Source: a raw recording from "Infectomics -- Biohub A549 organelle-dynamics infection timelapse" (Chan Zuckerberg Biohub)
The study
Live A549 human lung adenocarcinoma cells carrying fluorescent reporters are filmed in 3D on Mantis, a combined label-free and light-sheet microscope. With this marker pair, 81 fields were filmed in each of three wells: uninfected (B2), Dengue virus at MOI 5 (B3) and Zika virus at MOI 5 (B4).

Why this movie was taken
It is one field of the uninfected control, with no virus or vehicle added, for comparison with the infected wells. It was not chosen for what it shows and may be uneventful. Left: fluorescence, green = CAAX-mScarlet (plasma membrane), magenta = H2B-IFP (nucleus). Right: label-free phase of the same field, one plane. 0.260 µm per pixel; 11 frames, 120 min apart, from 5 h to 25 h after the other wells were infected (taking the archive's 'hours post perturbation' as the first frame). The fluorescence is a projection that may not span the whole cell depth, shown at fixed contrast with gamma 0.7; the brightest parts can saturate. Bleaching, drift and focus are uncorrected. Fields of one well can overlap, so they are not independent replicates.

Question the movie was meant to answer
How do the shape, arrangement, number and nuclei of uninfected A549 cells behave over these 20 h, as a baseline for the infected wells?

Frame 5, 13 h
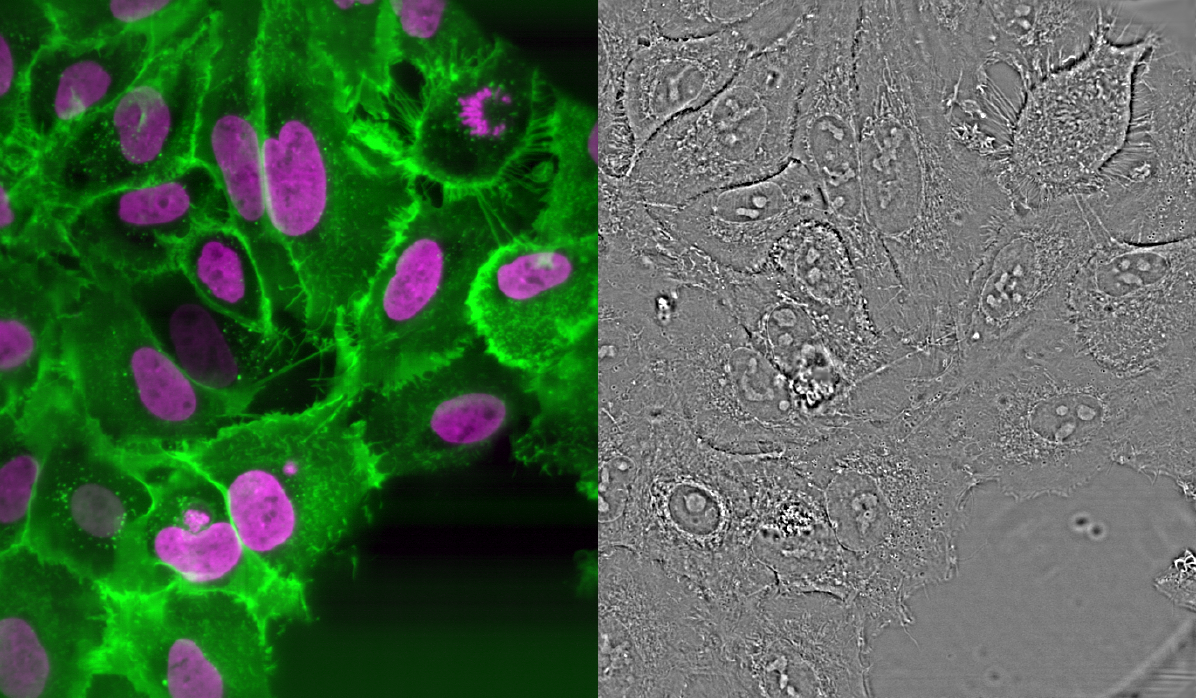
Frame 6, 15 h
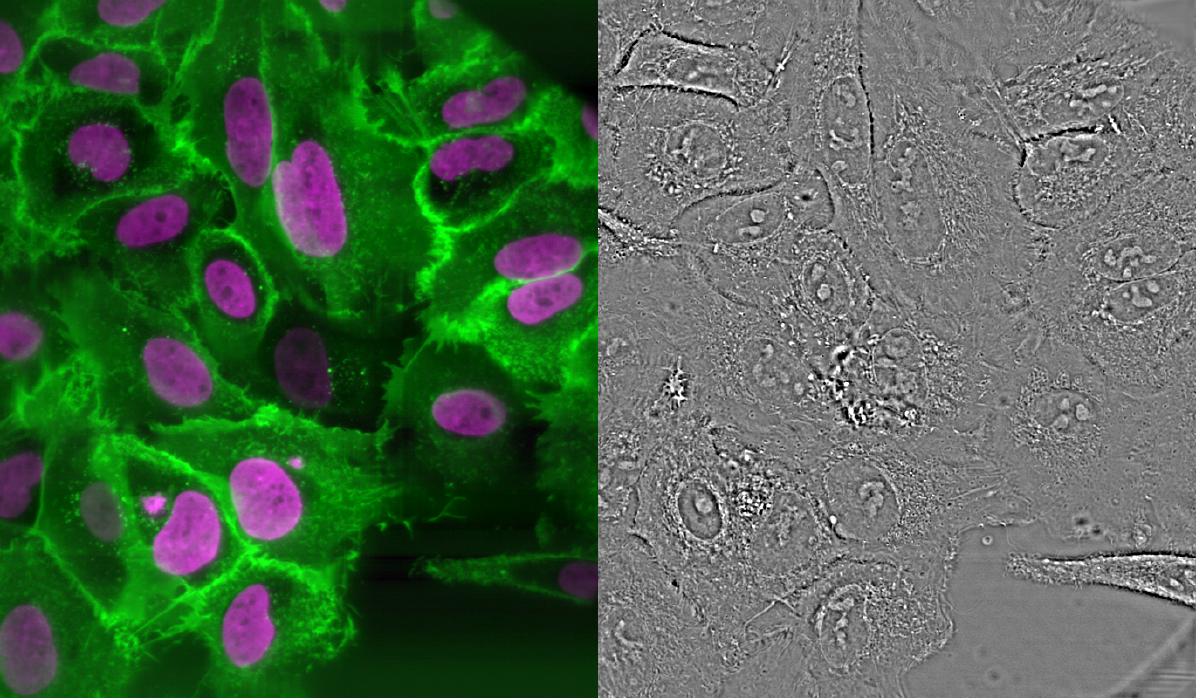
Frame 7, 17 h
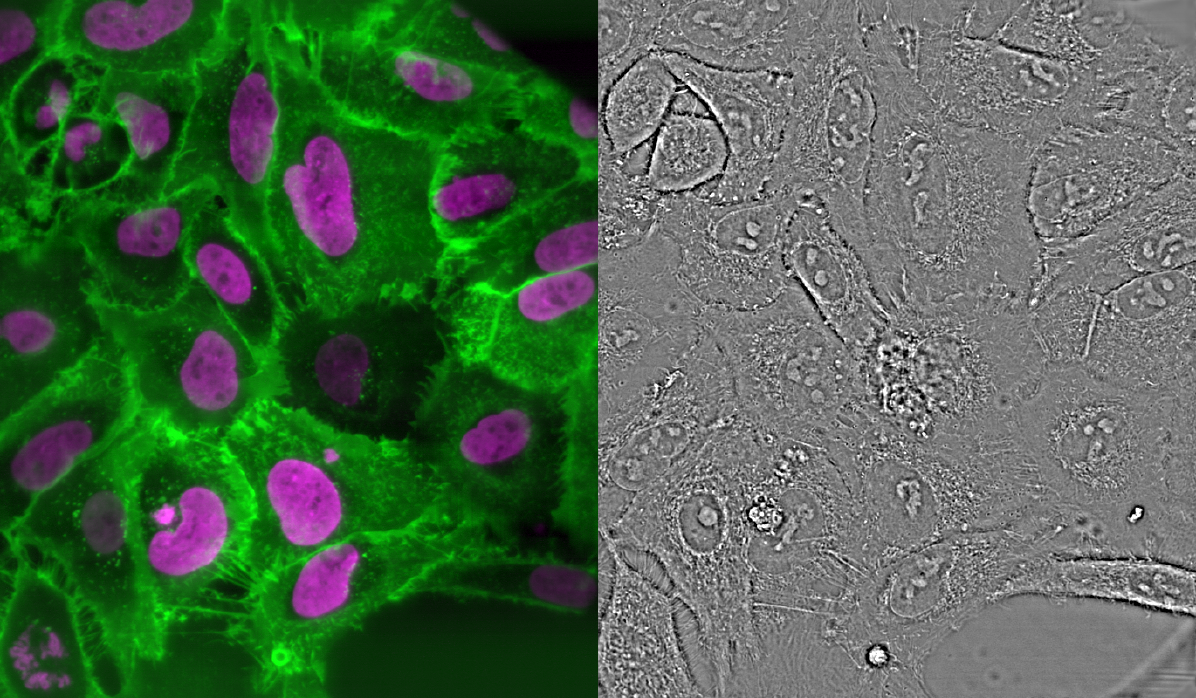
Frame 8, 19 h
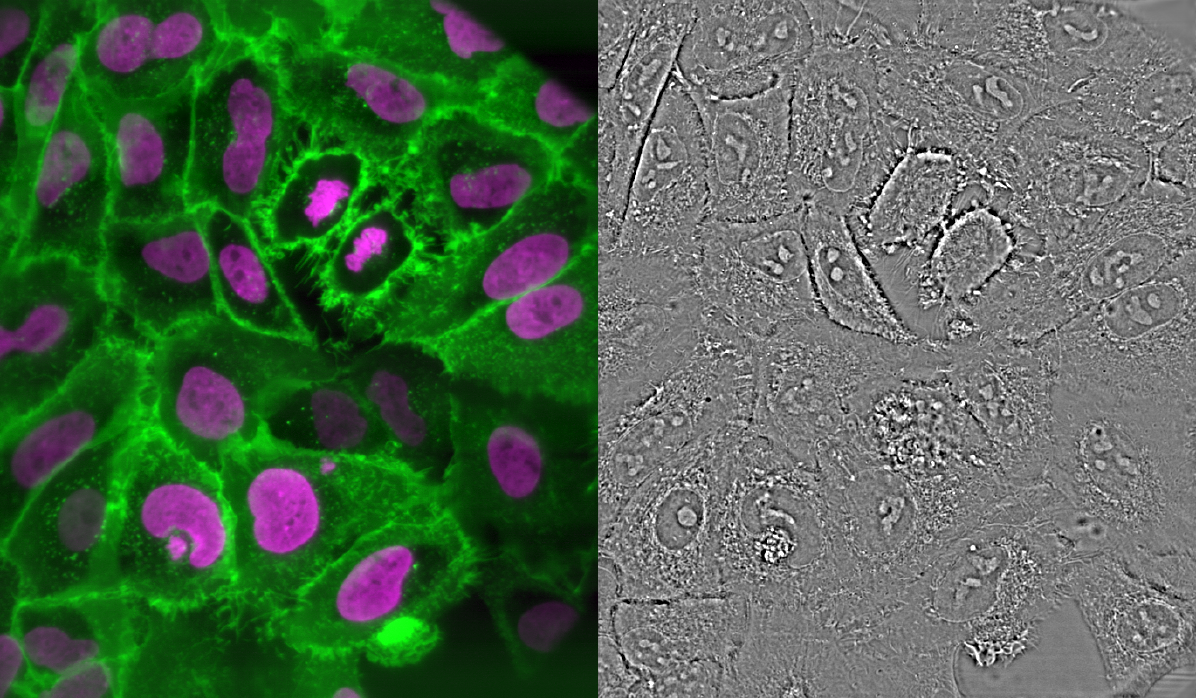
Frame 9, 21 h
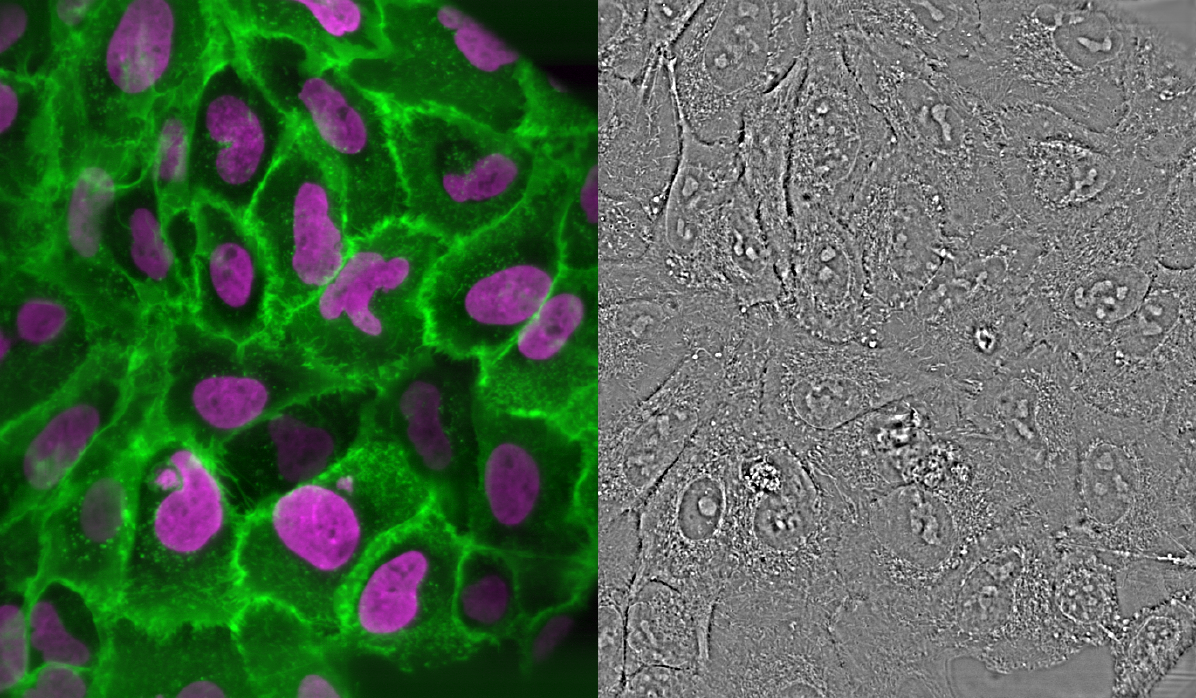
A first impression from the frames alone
A ringed H2B body stays docked in a nuclear indentation that moves around the nucleus for about 12 h. The body sits above the nucleus at 13 h, to the left at 15-17 h, below at 19 h, upper left at 21 h and in the upper notch at 23 h, and the concavity faces it nearly every time. Passive debris pressing by chance need not stay at the deepest point of the nucleus. Phagosomes are known to be carried by dynein toward the centrosome, and nuclei often indent there. The body may therefore mark the microtubule-organising centre, with nucleus and centrosome repositioning relative to each other. The co-movement is seen; the centrosome link is a guess.

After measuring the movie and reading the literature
Swallowed cell debris sits in a nuclear dent
In one uninfected lung cancer cell, debris carrying a DNA marker, probably a swallowed dead neighbour, lies beside the nucleus for 12 hours and for the last 8 of them sits in a deep dent that faces it.

First, what could not be tested. There is no centrosome, microtubule or lysosome marker, no 3D volume and only one frame every 2 h, so neither the centrosome idea nor mechanical pressing is demonstrated. The finding is one cell in one movie.

What is seen: from 13 to 25 h an H2B-positive body with a granular phase texture and a CAAX ring lies beside a bean-shaped nucleus in 7 of 7 frames. Its direction from the nucleus ranges from above, to upper left, below, upper left, upper right and upper left. The deepest concavity faces it within 5 degrees in 5 of 7 frames, 13 degrees in one and 26 in one. The dent is only about 1 µm deep at 13-15 h, and at 15 h the core is 2 µm from the nucleus. Tight docking is therefore shown for 17-25 h, about 8 h rather than 12.

Phase suggests the origin: a rounded refractile object over the cell at 5-7 h, a granular mass at 9-11 h, then the ringed body. This fits an engulfed dead neighbour, identified by eye. H2B in the body dims, but gamma and saturation prevent a rate.

The first reader argued that debris pressing by chance need not sit at the deepest point. A pressing body creates the deepest point, so that argument fails. Nuclei denting around posts (PMC9376816) and lipid droplets (PMC10120019), and crescent nuclei in cell-in-cell structures (PMC10907354), are known. What remains new is only this moving example.

Evidence on the centrosome is weak and mixed. The body matches the puncta and cell-centroid directions at 13 and 25 h, but puncta lie 55-148 degrees away in the other five frames, and the body is 10-14 µm from the cell centroid at 21-23 h. The puncta are not a validated proxy.

Whether the nucleus turns with the body is unresolved. Several texture matches resemble the body shift, but others oppose it, the H2B scores never exceed the wrong-nucleus maximum, and only 2 of 6 phase scores pass the null 95th percentile.

Against pressing as a general effect: a second corpse in the movie made no stable dent, none of 5 other movies showed a like event on sampled views, and notched nuclei without a body exist. The projection could hide a body above or below the nucleus, and the watershed may favour agreement, though the bent rim is visible in the raw images.

I rate it a clear single example of a known kind.

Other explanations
1. Body held at the centrosome, which moves relative to the nucleus (about 12%). Untested directly. FOR: large phagosomes are transported persistently to the nucleus with dynein contributing (PMC5719076); at 13 and 25 h the body lies within 8 degrees of the hand-drawn cell-centroid direction and within 22 degrees of the CAAX-puncta direction. AGAINST: at 15, 17, 19, 21, 23 h body minus puncta is -100, 102, 55, -134, -148 degrees; body minus cell-centroid is -7, 52, 38, -135, -141; body lies 9.9-13.9 µm from the cell centroid at 21-23 h. Puncta are an unvalidated proxy with edge false positives, outlines are by hand; so weak evidence either way.
2. Dent arises independently and debris lodges in it (about 8%). FOR: body-free notched nuclei exist; shallow dent at 13-15 h. AGAINST: oval at 9 h, facing direction follows the body.
3. Entosis or live cell-in-cell (about 8%). FOR: crescent outer nucleus. AGAINST: already granular by 9 h, no intact inner nucleus seen; but the 5-7 h object could have been alive.
4. Host micronucleus or bleb (about 4%). AGAINST: granular, CAAX-ringed, separate at 15 h; the neighbouring cell's real micronucleus is small and makes no dent.
5. Projection overlap only (about 3%). AGAINST: nuclear rim bends around the body in 5 of 7 frames. No 3D check possible.

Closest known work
Nearest: PMC9376816 (passages opened): nuclei form transient deep local invaginations around internalised microposts. Same: local, changeable dent around an object. Differs: fixed posts, migrating cells. What is left as new: only that the object is a mobile, probably engulfed corpse followed for hours in one A549 cell.
PMC10120019 (passages opened): lipid droplets indent hepatocyte nuclei; same internal inclusion idea, different object and cell.
PMC10907354 (passages opened): entosis review, crescent outer-cell nucleus beside a large vacuole; same geometry, live-cell entry.
PMC5719076 (passages opened): 3 µm phagosomes go persistently to the nucleus in macrophages; no nuclear dent in the passages read.
PMC9674339 (passages opened): microglial centrosome moves toward branch-mediated phagosomes only; no nuclear dent in the passages read.
Seen in search only: PMC7563411, PMC5158079.

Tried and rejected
Nuclear rotation against body shift (39, 7, 106, -119, -79, 77 degrees for the six intervals):
- H2B, first version, outline-sensitive: 70, -10, 85, -55, -100, 60.
- Phase, first version: 60, -15, 90, 100, 145, 55.
- H2B, masked: 50, -15, -100, 140, -70, 105; peaks 0.31-0.51 against a wrong-nucleus null of mean 0.39, max 0.58 (54 comparisons), so none exceeds the null maximum.
- Phase, masked: 60, -15, 90, -45, -40, 55; with a larger body mask 60, -15, 85, 95, -45, 55, of which only 2 of 6 exceed the null 95th percentile (0.568; 42 comparisons).
The 19-21 h interval disagrees between methods. Rotation together is not shown.
Neighbour rotation: median 20 degrees in 13 pairs with score above 0.5, linked only by position; not a firm control.
CAAX puncta as centrosome proxy: unvalidated.
Dent depth in all nuclei: 26-50% exceed 2.5 µm, but touching nuclei merge and create false dents, so neither rarity nor frequency of dents can be claimed; first attempt failed on a library attribute.
Second corpse: followed by eye 5-25 h, host uncertain, no stable dent.

